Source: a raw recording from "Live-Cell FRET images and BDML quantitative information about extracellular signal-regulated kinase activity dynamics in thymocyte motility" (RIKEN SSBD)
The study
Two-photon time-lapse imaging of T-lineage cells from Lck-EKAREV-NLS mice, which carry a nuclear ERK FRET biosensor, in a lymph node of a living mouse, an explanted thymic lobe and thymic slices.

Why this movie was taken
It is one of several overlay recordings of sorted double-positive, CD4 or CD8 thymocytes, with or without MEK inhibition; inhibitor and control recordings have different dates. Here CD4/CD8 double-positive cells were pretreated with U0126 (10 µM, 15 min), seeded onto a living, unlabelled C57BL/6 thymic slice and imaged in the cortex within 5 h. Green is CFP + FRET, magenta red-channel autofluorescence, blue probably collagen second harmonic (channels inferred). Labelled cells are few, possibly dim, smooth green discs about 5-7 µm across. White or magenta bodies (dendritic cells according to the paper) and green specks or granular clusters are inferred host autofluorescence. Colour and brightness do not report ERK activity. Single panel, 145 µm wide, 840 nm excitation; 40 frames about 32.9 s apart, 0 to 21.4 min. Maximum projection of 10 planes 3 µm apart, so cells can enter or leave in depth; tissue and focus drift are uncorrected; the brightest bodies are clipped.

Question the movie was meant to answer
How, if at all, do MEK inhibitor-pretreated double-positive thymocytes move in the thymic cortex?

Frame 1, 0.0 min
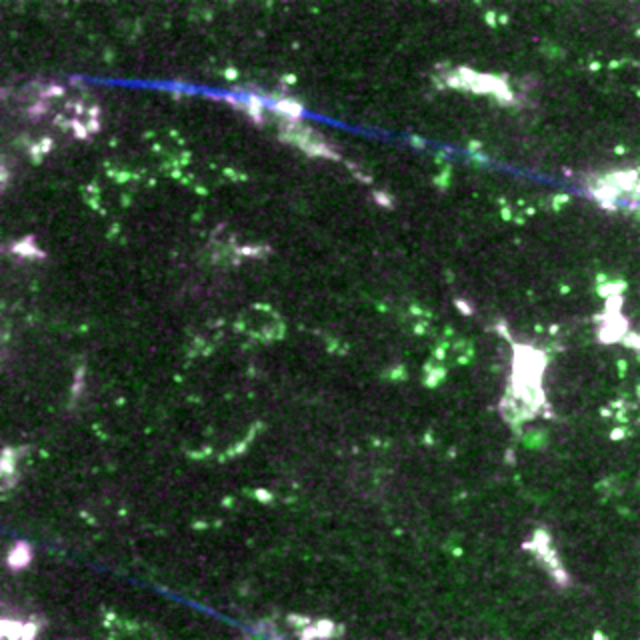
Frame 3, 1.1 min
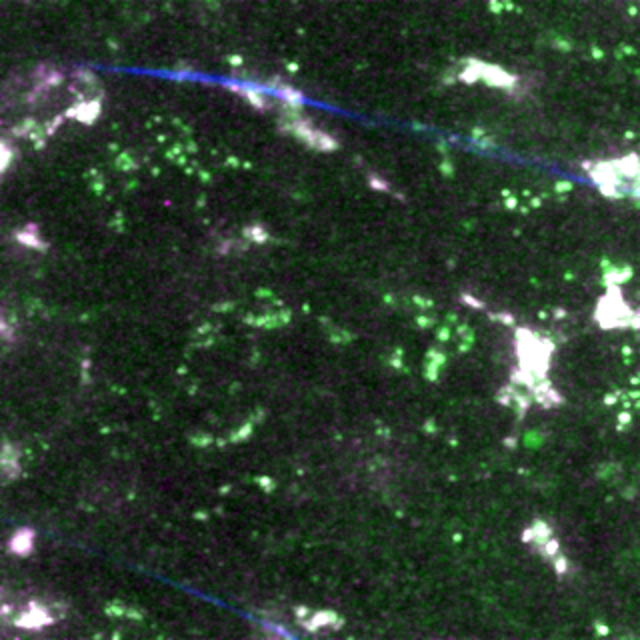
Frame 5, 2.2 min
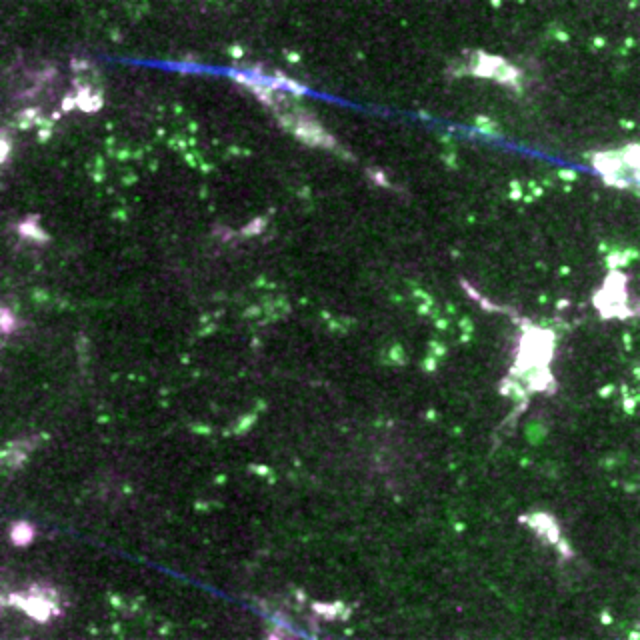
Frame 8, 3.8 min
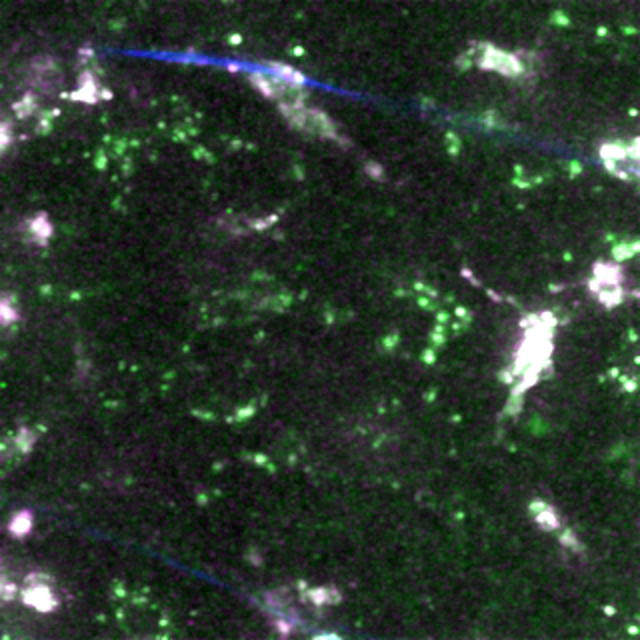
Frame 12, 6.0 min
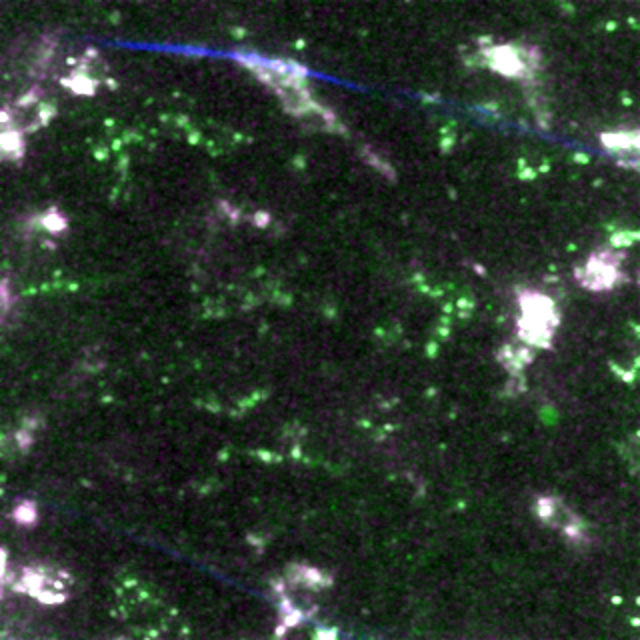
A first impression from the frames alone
Slow average comes from long pauses; running speed itself looks near normal. Seen: the nucleus idles for minutes at a time, yet between about 15.4 and 17.0 min it covers roughly 12-14 µm relative to the field, or about 7-8 µm/min, with host tissue shifting only slightly. The track mean in the notes is about 2.4 µm/min. Inference: in this cell the fraction of time spent running, rather than motor speed, sets the low mean. If that held across cells, MEK inhibition (or lack of it) should be tested on pause duration and run speed separately, because mean speed alone would hide opposite effects. One cell without a matched control cannot say which is altered.

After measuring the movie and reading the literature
Young immune cell lingers, then makes brief dash
One immature immune cell in a mouse thymus slice wandered slowly in small areas for minutes and then moved about three times faster for two minutes; the burst is real in the flattened image, but the slow periods are not true stops and the movies cannot say what the drug did.

What could not be tested comes first. There is no 3D track, no adequate control and no pooled pause segmentation, and the one direct test for two motion states is not decisive.

The question is whether this thymocyte is slow because it pauses or because it runs slowly. I tracked the nucleus to frame 33, where it fades, and corrected for about 14.6 µm of slice drift.

The dash is seen. Between 15.4 and 17.0 min this one nucleus covers 12.7 µm relative to the host while the tissue shifts about 0.6 µm; three drift estimates agree (12.2-12.7 µm). Over frames 28-32 the net speed is 6.6-6.9 µm/min. Discs are located to 0.19 µm per axis, and host tiles have median residual speeds of 0.3-1.0 µm/min.

The pauses are overstated. In the two slow phases the nucleus stays within a radius of 1.5-2.1 µm, yet steps average 2.0-2.3 µm/min and only 28-31% fall below 2. Frames 16-20 are intermediate, at 4.2 µm/min. Mean speed is 3.1 µm/min, or 2.5 without the run. That slow time holds the mean below burst speed is near arithmetic.

Are there separable states? Of four inhibitor-pretreated tracks of 30 or more frames, two are more uneven than a fitted random walk (p 0.0005 and 0.003) and two are not (0.08, 0.56). Two states improve on one by at most 1.8 BIC units, and are worse in two of the four. A single broad speed distribution remains possible.

Could the data format produce it? The projection cannot create a 12.7 µm lateral run, but it can hide z movement in slow phases. The brightness proxy shows no significant relation with speed, though brightness changes slightly more in slow phases. Steps of 33 s average out shorter stops and turns. The chosen excerpt contains the fastest window.

No treatment effect can be read. DP1 has no usable cell; the controls give one usable 9-step track, faster (5.5 µm/min) and without a slow phase. Short inhibitor tracks are fast too (9.9 and 5.3 µm/min, three steps each).

The source paper, PMC6277225, plots mean track speed and reports that inhibition increases DP motility; the passages read do not split runs from pauses. Migratory pauses of thymocytes on slices are described in PMC8116051, and changed mean speed through pausing alone in PMC5747518. What remains is a small new case of known behaviour; the cause is untested.

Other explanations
1. One continuous walk with a broad speed distribution, the run being its tail: fits 2 of 4 inhibitor tracks of 30 or more frames; for the other 2 the Gaussian form is disfavoured, but a heavier-tailed single state was not tested and BIC barely prefers two states. About 25%.
2. Axial movement hidden by the projection: speed and change of brightness are not significantly related (Spearman -0.29, p 0.11), and brightness changes slightly more in slow phases than in the run (3.4 against 2.3 units), which goes weakly against my reading. The disc stays visible in frames 1-32, so sustained one-way axial travel is unlikely; back-and-forth z motion within the roughly 27 µm stack is not excluded. About 12%.
3. Tissue or stage drift: cannot make the run (0.6 against 12.7 µm), though it inflates slow steps. About 1%.
4. Hand-over between two cells: a similar disc is seen in every frame 27-32, and the second cell is separate. About 2%.
5. Drug-specific change of pause time: cannot be judged.

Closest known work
Nearest, PMC8116051 (opened): thymocytes on thymic slices show calcium signals linked to a migratory pause during positive selection, citing earlier work with roughly 4-minute signals; it compares speed in signalling and non-signalling parts of the same track. Same: slow and faster portions within one track on slices. Differs: TCR-transgenic cells, calcium readout, no MEK inhibitor. What is left as new: only that 2 of 4 inhibitor-pretreated DP tracks show uneven motion.
PMC5747518 (opened): Orai1 block raises mean T-cell speed through less frequent pausing rather than faster movement, the same analysis the finding proposes. Differs: human mature T cells, calcium channel rather than MEK.
PMC3660248 (opened): cortical DP thymocytes arrest within minutes of cognate peptide. Differs: added antigen, sustained arrest.
PMC5647329 (abstract only): T cells in inflamed lung switch between confined and almost straight migration; different cell and tissue.
PMC6277225 (source, opened): mean speed and ERK correlation in the passages read.

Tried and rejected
Drift as the cause of the run: rejected with three estimates. Localisation noise: rejected with synthetic discs and host tiles. Single random walk: disfavoured in 2 of 5 tracks tested, not in the other 3, of which one fit is degenerate (D2d) and one object unreliable (C5a). Two-state model: BIC +1.8, +0.1, -5.6, -6.1, -8.3, -6.6 for six tracks, so not established. Brightness as a z proxy: uninformative. Automatic linking: dominated by host specks in DP1 and control cortex5, so not pooled. Control-versus-inhibitor comparison: abandoned; taken at face value the one usable control track (5.5 µm/min over 9 steps) is faster than the four inhibitor tracks of 30 or more frames (3.1-3.6). Short inhibitor tracks are faster too: the second cell in the main movie 9.9 (3 steps) and one in DP2 5.3 (3 steps); control fragments 7.7 (2 steps) and 2.9 (3 steps). Fast cells leave the view sooner, so short tracks are biased (bias is inference). "Near normal" running speed could not be checked: no reference DP running speed in the passages read.

